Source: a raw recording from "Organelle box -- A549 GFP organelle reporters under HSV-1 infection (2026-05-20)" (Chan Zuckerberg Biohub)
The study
Live A549 human lung adenocarcinoma cells, each well carrying one GFP-tagged organelle marker, were left uninfected or infected with mCherry-tagged herpes simplex virus 1 (HSV-1) at MOI 3, and imaged on a spinning-disk confocal every 3 h.

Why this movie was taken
It is one of nine uninfected control fields (well D2) for the MAP4 marker, for comparison with 16 infected fields (well C2); it was not chosen for what it shows. No virus was added here. Four panels show one field: top left, GFP-MAP4 (microtubule marker), maximum projection that may not span the cells' whole depth; top right, label-free phase reconstructed from brightfield, one plane; bottom left, the viral mCherry channel, one plane; bottom right, Hoechst (DNA), one plane. There are 8 frames, at 0, 3, 6, 9, 12, 15, 18 and 21 h after virus was added to the infected wells; 0.349 µm per pixel. Contrast is fixed across the set; fluorescence is shown with gamma 0.7 and the brightest parts can saturate. Bleaching, drift and focus are uncorrected. Cells can move, divide or detach unseen between frames. Fields of one well may overlap and are not independent replicates.

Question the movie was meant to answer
Without virus, do the MAP4 signal, cell appearance, nuclei and mCherry channel change over 21 h, and if so how?

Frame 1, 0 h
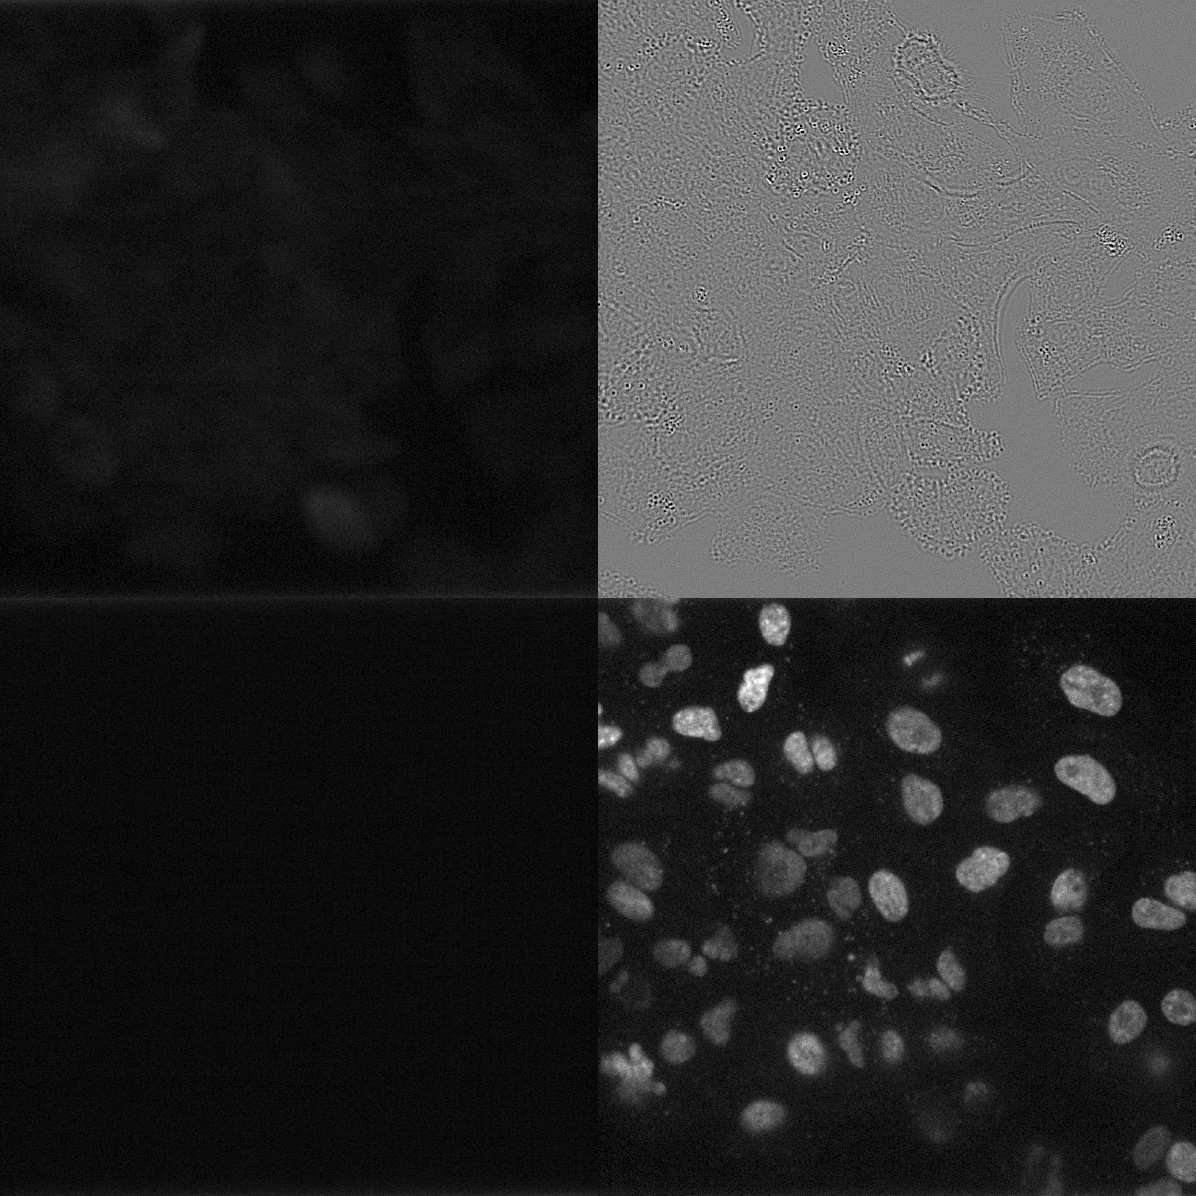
These A549 cells are lung adenocarcinoma cells that grow as a spread, adherent epithelial sheet. MAP4 binds along microtubules, stabilises them and influences motor traffic, so GFP-MAP4 should report the interphase array and, in division, the spindle. HSV-1 capsids are known to ride microtubules to the nucleus, and infection later disrupts the array (PMC2882321). This uninfected field tests what MAP4, nuclei and cell shape do over 21 h without virus.

At the start the cells are well spread, forming a nearly continuous sheet split by an open channel, with bare substrate at its upper and lower edges that leaves room to spread. The population is cycling: one rounded cell near the upper edge holds two separated, compact chromatin bars, so it is in anaphase or early telophase. Another rounded cell at the gap's far side has only blurred Hoechst signal, so it probably sits above the focal plane, entering division or loosening.

Most nuclei are interphase ovals, but many are lobed, paired or fragmented-looking. This may reflect A549 aneuploidy, failed divisions or overlapping cells; many nuclei are blurred, and some stress or death cannot be excluded.

GFP-MAP4 is very faint, with one brighter cell and no resolved filaments. Since nuclei are blurred too, poor focus is the likeliest cause and low reporter expression cannot be inferred; other uninfected fields of this well already show filaments at this time. The viral mCherry channel is dark, as expected without virus.

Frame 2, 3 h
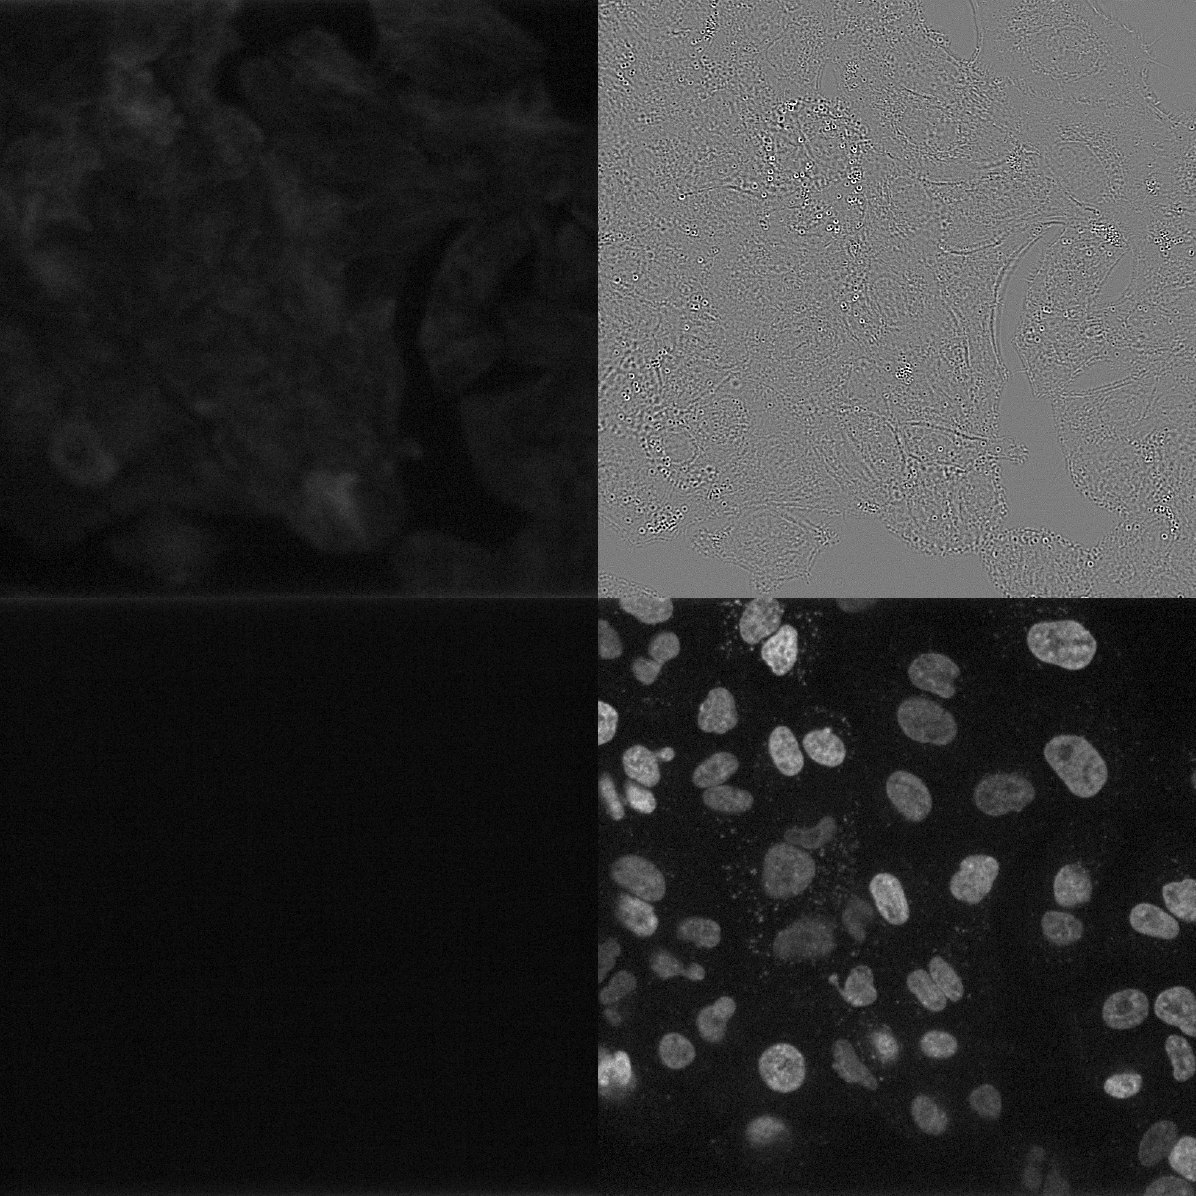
The sheet is dividing and spreading without virus. The rounded cell beyond the gap has flattened, and two small, compact nuclei now flank its position. It therefore probably completed mitosis, which favours division over the loosening suggested earlier. The anaphase cell near the upper edge has also flattened. A decondensed, dented nucleus lies at its site, but its sister cannot be identified, so the outcome of cytokinesis is unclear. Neighbouring cells have covered much of the upper opening.

Several ragged-looking nuclei, including a cluster beside the gap, now appear as smooth ovals or pairs. This weakens the earlier suspicion of death, although cell flattening and sharper focus could both contribute.

GFP-MAP4 has risen modestly across many cells, showing faint fibrous texture and, around one nucleus, a cytoplasmic ring consistent with nuclear exclusion. More reporter, spreading or focus could explain this. Hoechst puncta beside some nuclei are also clearer, perhaps dye in vesicles. mCherry remains dark.

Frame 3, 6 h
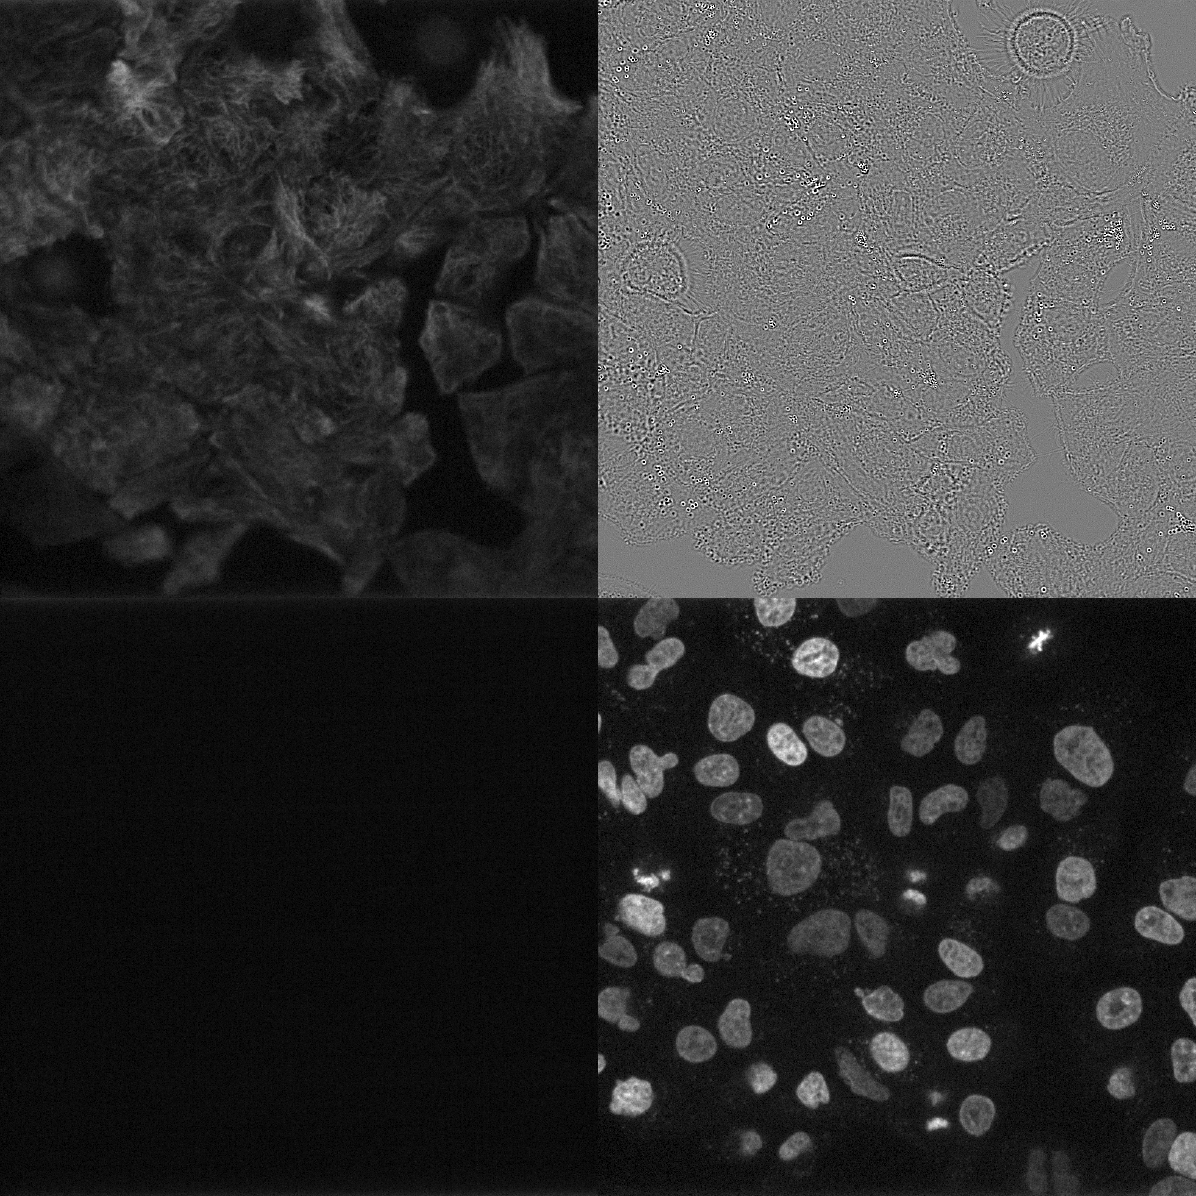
The uninfected sheet is still cycling, with several cells now caught in M phase. Near the upper edge, a cell that was flat at 3 h has rounded, leaving retraction fibres on the substrate, and its chromatin forms a compact metaphase-like plate. At the opposite side, another rounded cell holds irregular condensed chromatin with outlying pieces, probably prometaphase or misaligned chromosomes. Two paired compact masses, one mid-sheet and one near the lower edge, suggest anaphase or telophase. A large round nucleus near that edge has apparently given way to two smaller ones, probably daughters.

GFP-MAP4 now resolves a dense, curving interphase microtubule network. Both rounded cells are only dim blurs with no visible spindle, so the projection probably lies near the substrate. Sharper focus there could explain much of the gain, although reporter accumulation remains possible.

Several budded nuclei persist unchanged, favouring stable aneuploid shapes over death. mCherry remains dark.

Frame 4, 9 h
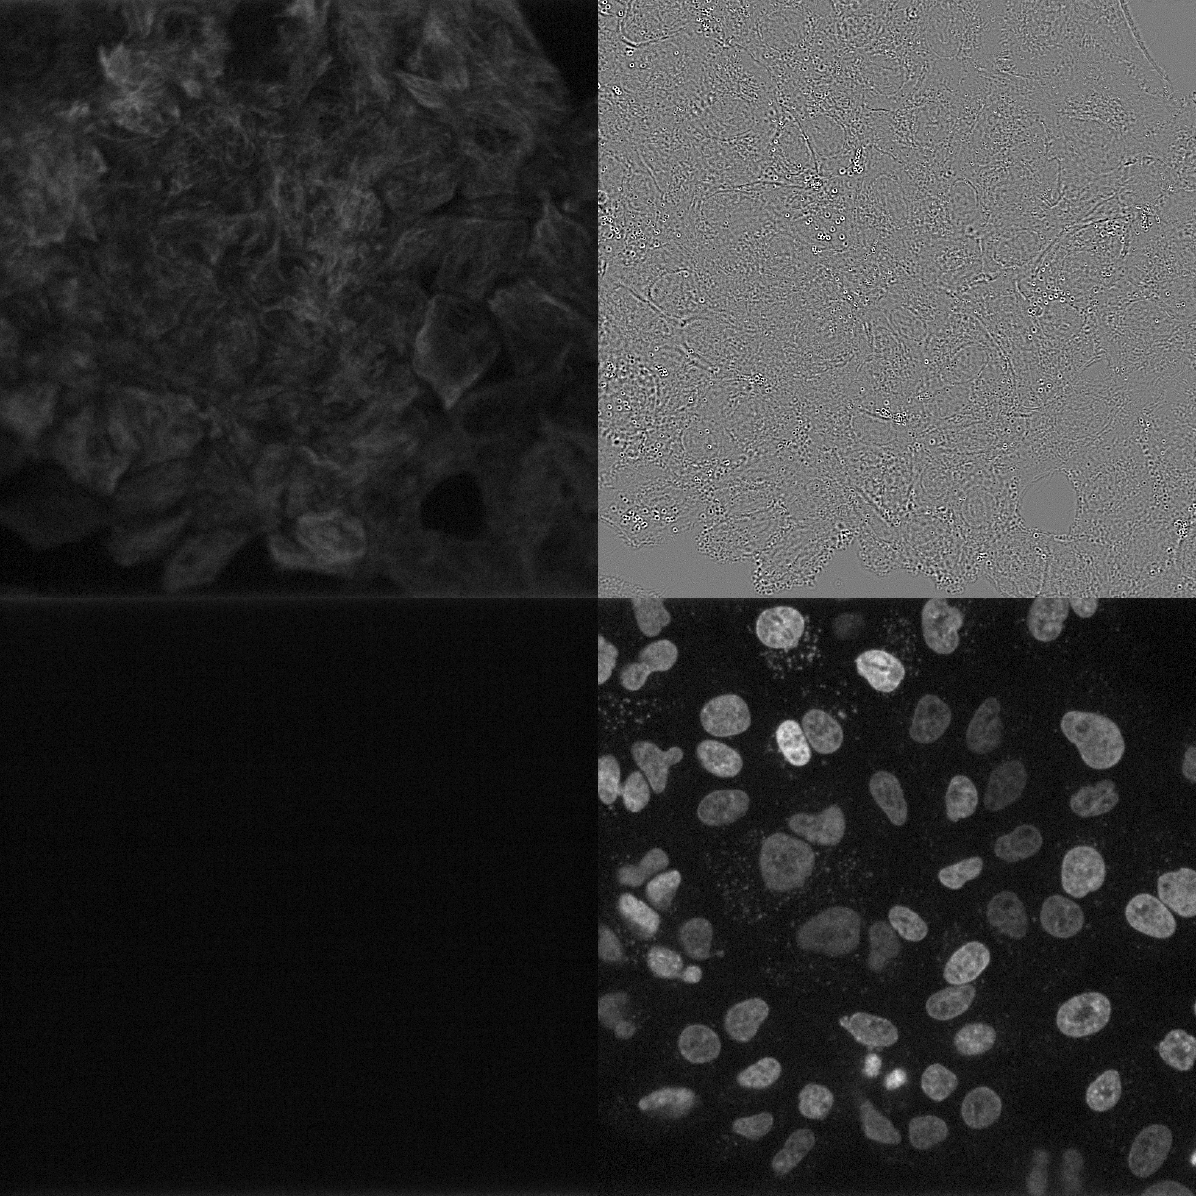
The uninfected sheet is completing its divisions and closing its gaps. Both rounded cells have flattened. A close nuclear pair at the upper edge is probably the metaphase cell's daughters. Two new nuclei, one strongly bent, lie where the cell with outlying chromosomes stood, so it probably divided, perhaps with imperfect segregation. The compact pair at the lower edge has given way to two small, decondensed nuclei, as expected after mitotic exit. The mid-sheet pair is also gone, but its daughters cannot be matched confidently. Just above the lower pair, a former interphase nucleus is replaced by two compact masses, probably a new telophase.

The channel between cell islands has closed to a small hole, probably through post-mitotic flattening and spreading or migration into free space; 3 h sampling cannot separate them.

The GFP-MAP4 network now extends across former openings without an obvious further overall rise, so the earlier gain has levelled off. Budded nuclei at the left persist, and mCherry stays dark.

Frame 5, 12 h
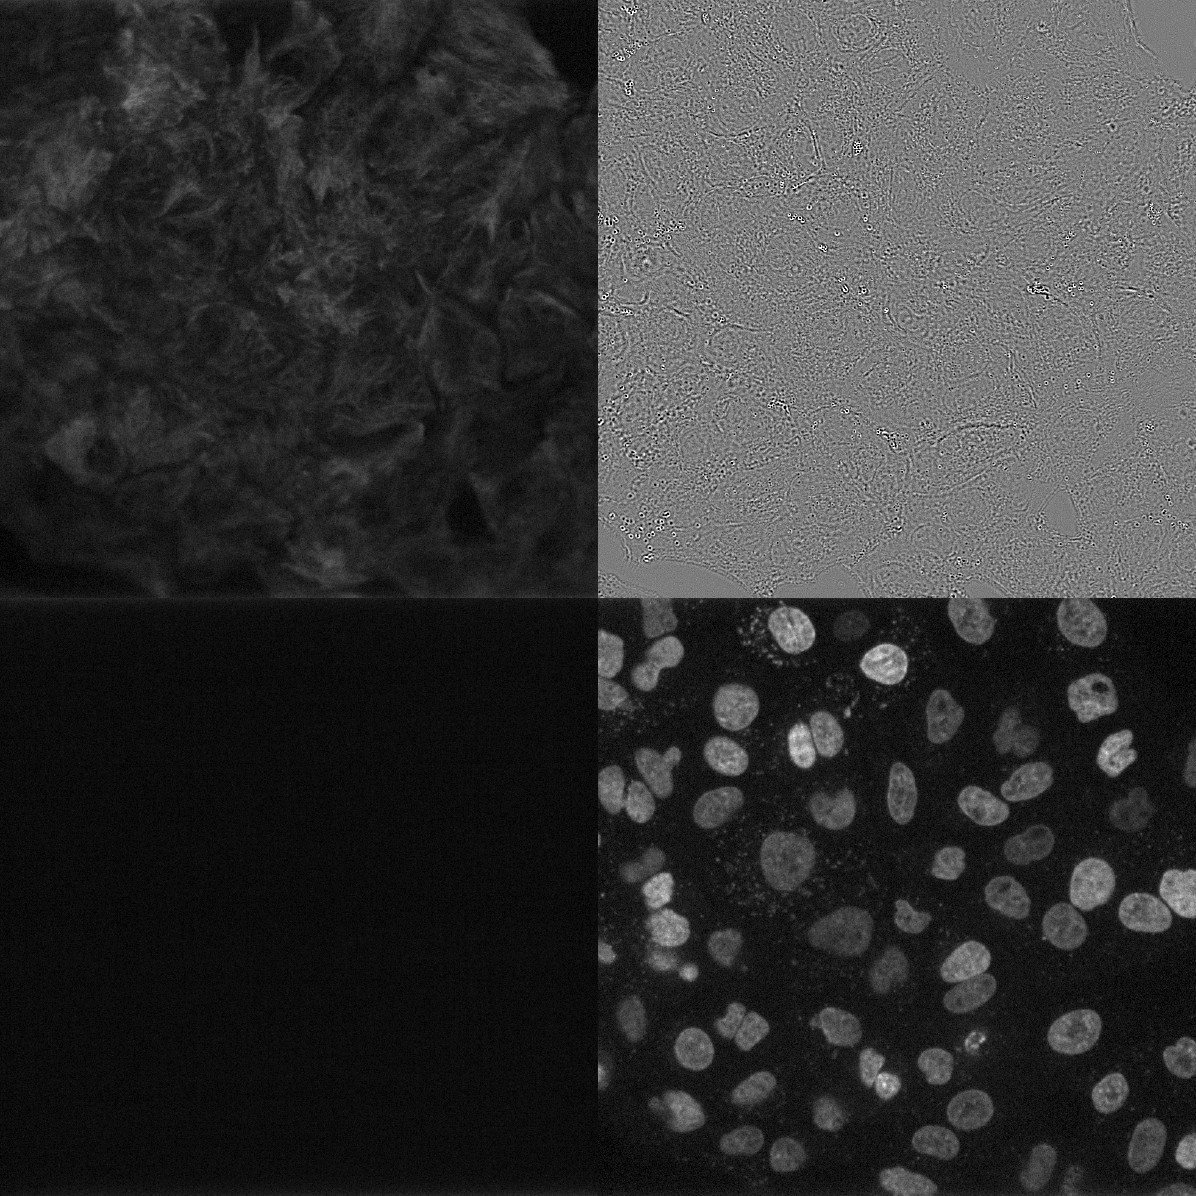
The uninfected sheet keeps cycling and spreading. The two compact masses near the lower edge have become larger, textured, abutting nuclei, which supports the earlier telophase reading: the daughters are decondensing chromatin as they enter G1. To their left, one oval nucleus has been replaced by a close pair of smaller ones, probably a division completed between frames. Toward the upper right, two irregular nuclei now lie where one large bean-shaped nucleus stood; this may be another division, but neighbours have moved too.

Another cell is probably in mitosis. To the right of the decondensing pair, an oval nucleus has given way to a small cluster of bright chromatin clumps, and the cell around it leaves a dark, lens-shaped footprint in MAP4, much as the rounded mitotic cells did at 6 h. The clumps are probably the edge of a chromosome mass lifted above the focal plane as the cell rounds; apoptotic condensation and fragmentation remain possible from this frame alone.

Cells along the lower margin have advanced into open space, and the small hole persists as a narrower wedge. The GFP-MAP4 network rearranges with cell shape but shows no sustained rise. mCherry stays dark.

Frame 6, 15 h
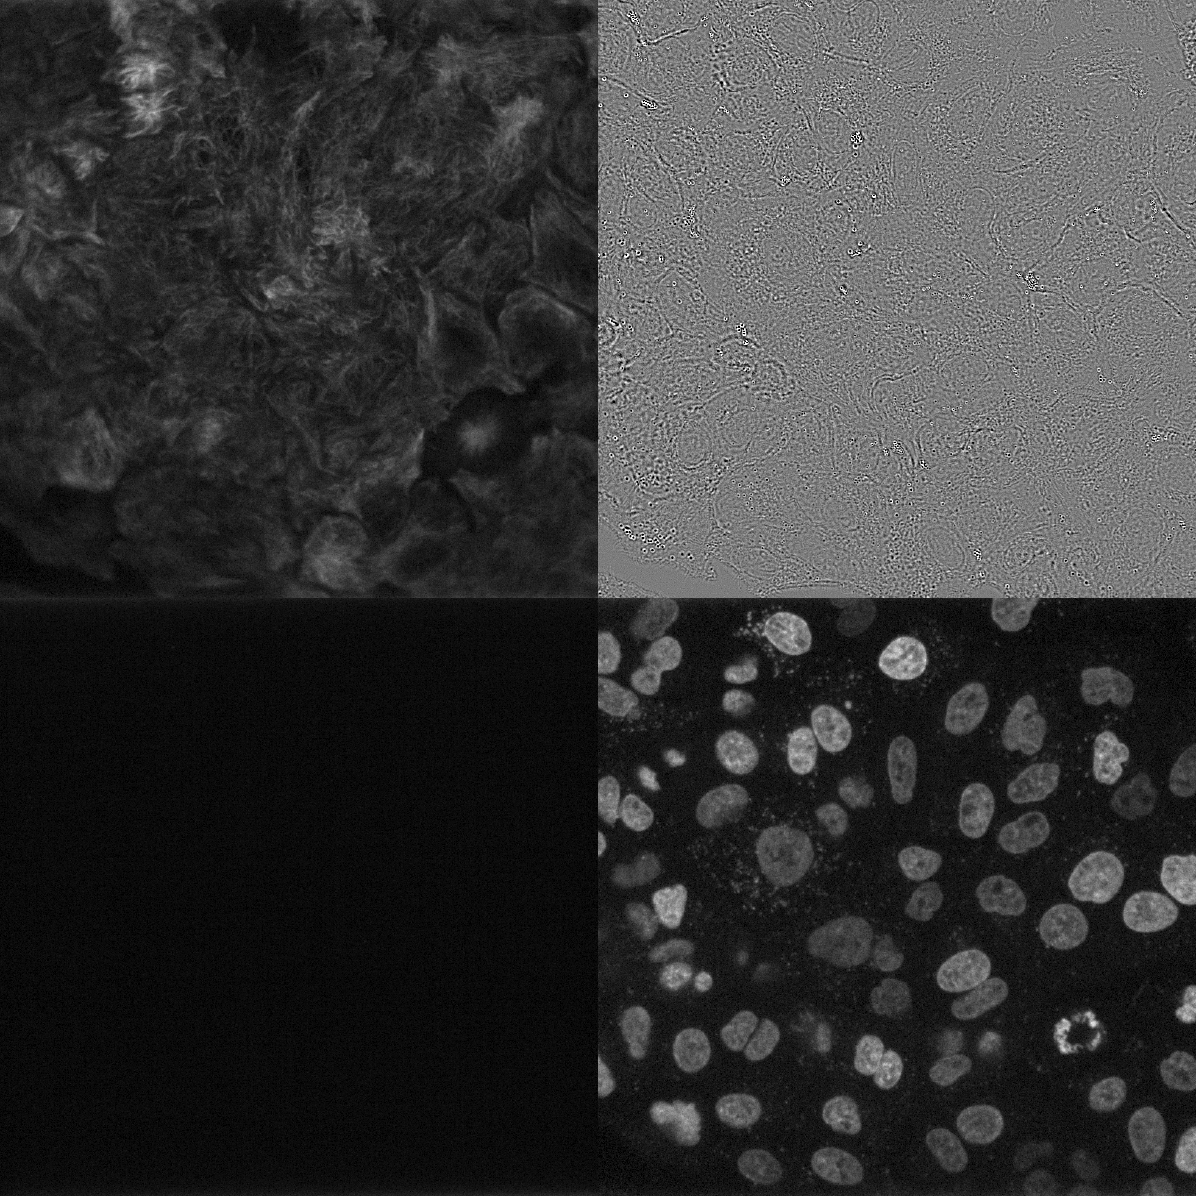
The uninfected sheet is still dividing, and one cell now shows its spindle. An oval interphase nucleus near the lower right has condensed into a chromosome ring around a bright GFP-MAP4 focus. This is probably prometaphase viewed along the spindle axis, with chromosomes gathered around spindle microtubules. The dim surroundings fit loss of the interphase array and rounding away from the substrate.

Two small, blurred nuclei flank the site of the 12 h chromatin clumps and MAP4 fibres have returned there, so that cell probably divided. Toward the upper left, one large nucleus has become two small ones, probably daughters, each under a bright patch of MAP4 bundles. Below and to their left, two compact masses replace a lobed nucleus, suggesting anaphase or telophase and that a budded nucleus need not block division. Nearer the left edge, below mid-height, another interphase nucleus has given way to two small blurred masses beneath two touching rounded cell outlines, probably a late division held above the focal plane. Beside the very large mid-sheet nucleus, a cleft nucleus has become two, each with about half its Hoechst signal: a division, or two abutting nuclei parting.

Cells have closed the remaining wedge. MAP4 filaments look sharper and locally brighter, but focus may contribute, so this is not clearly a reporter increase. mCherry stays dark, so these mitotic changes occur without detectable viral signal.

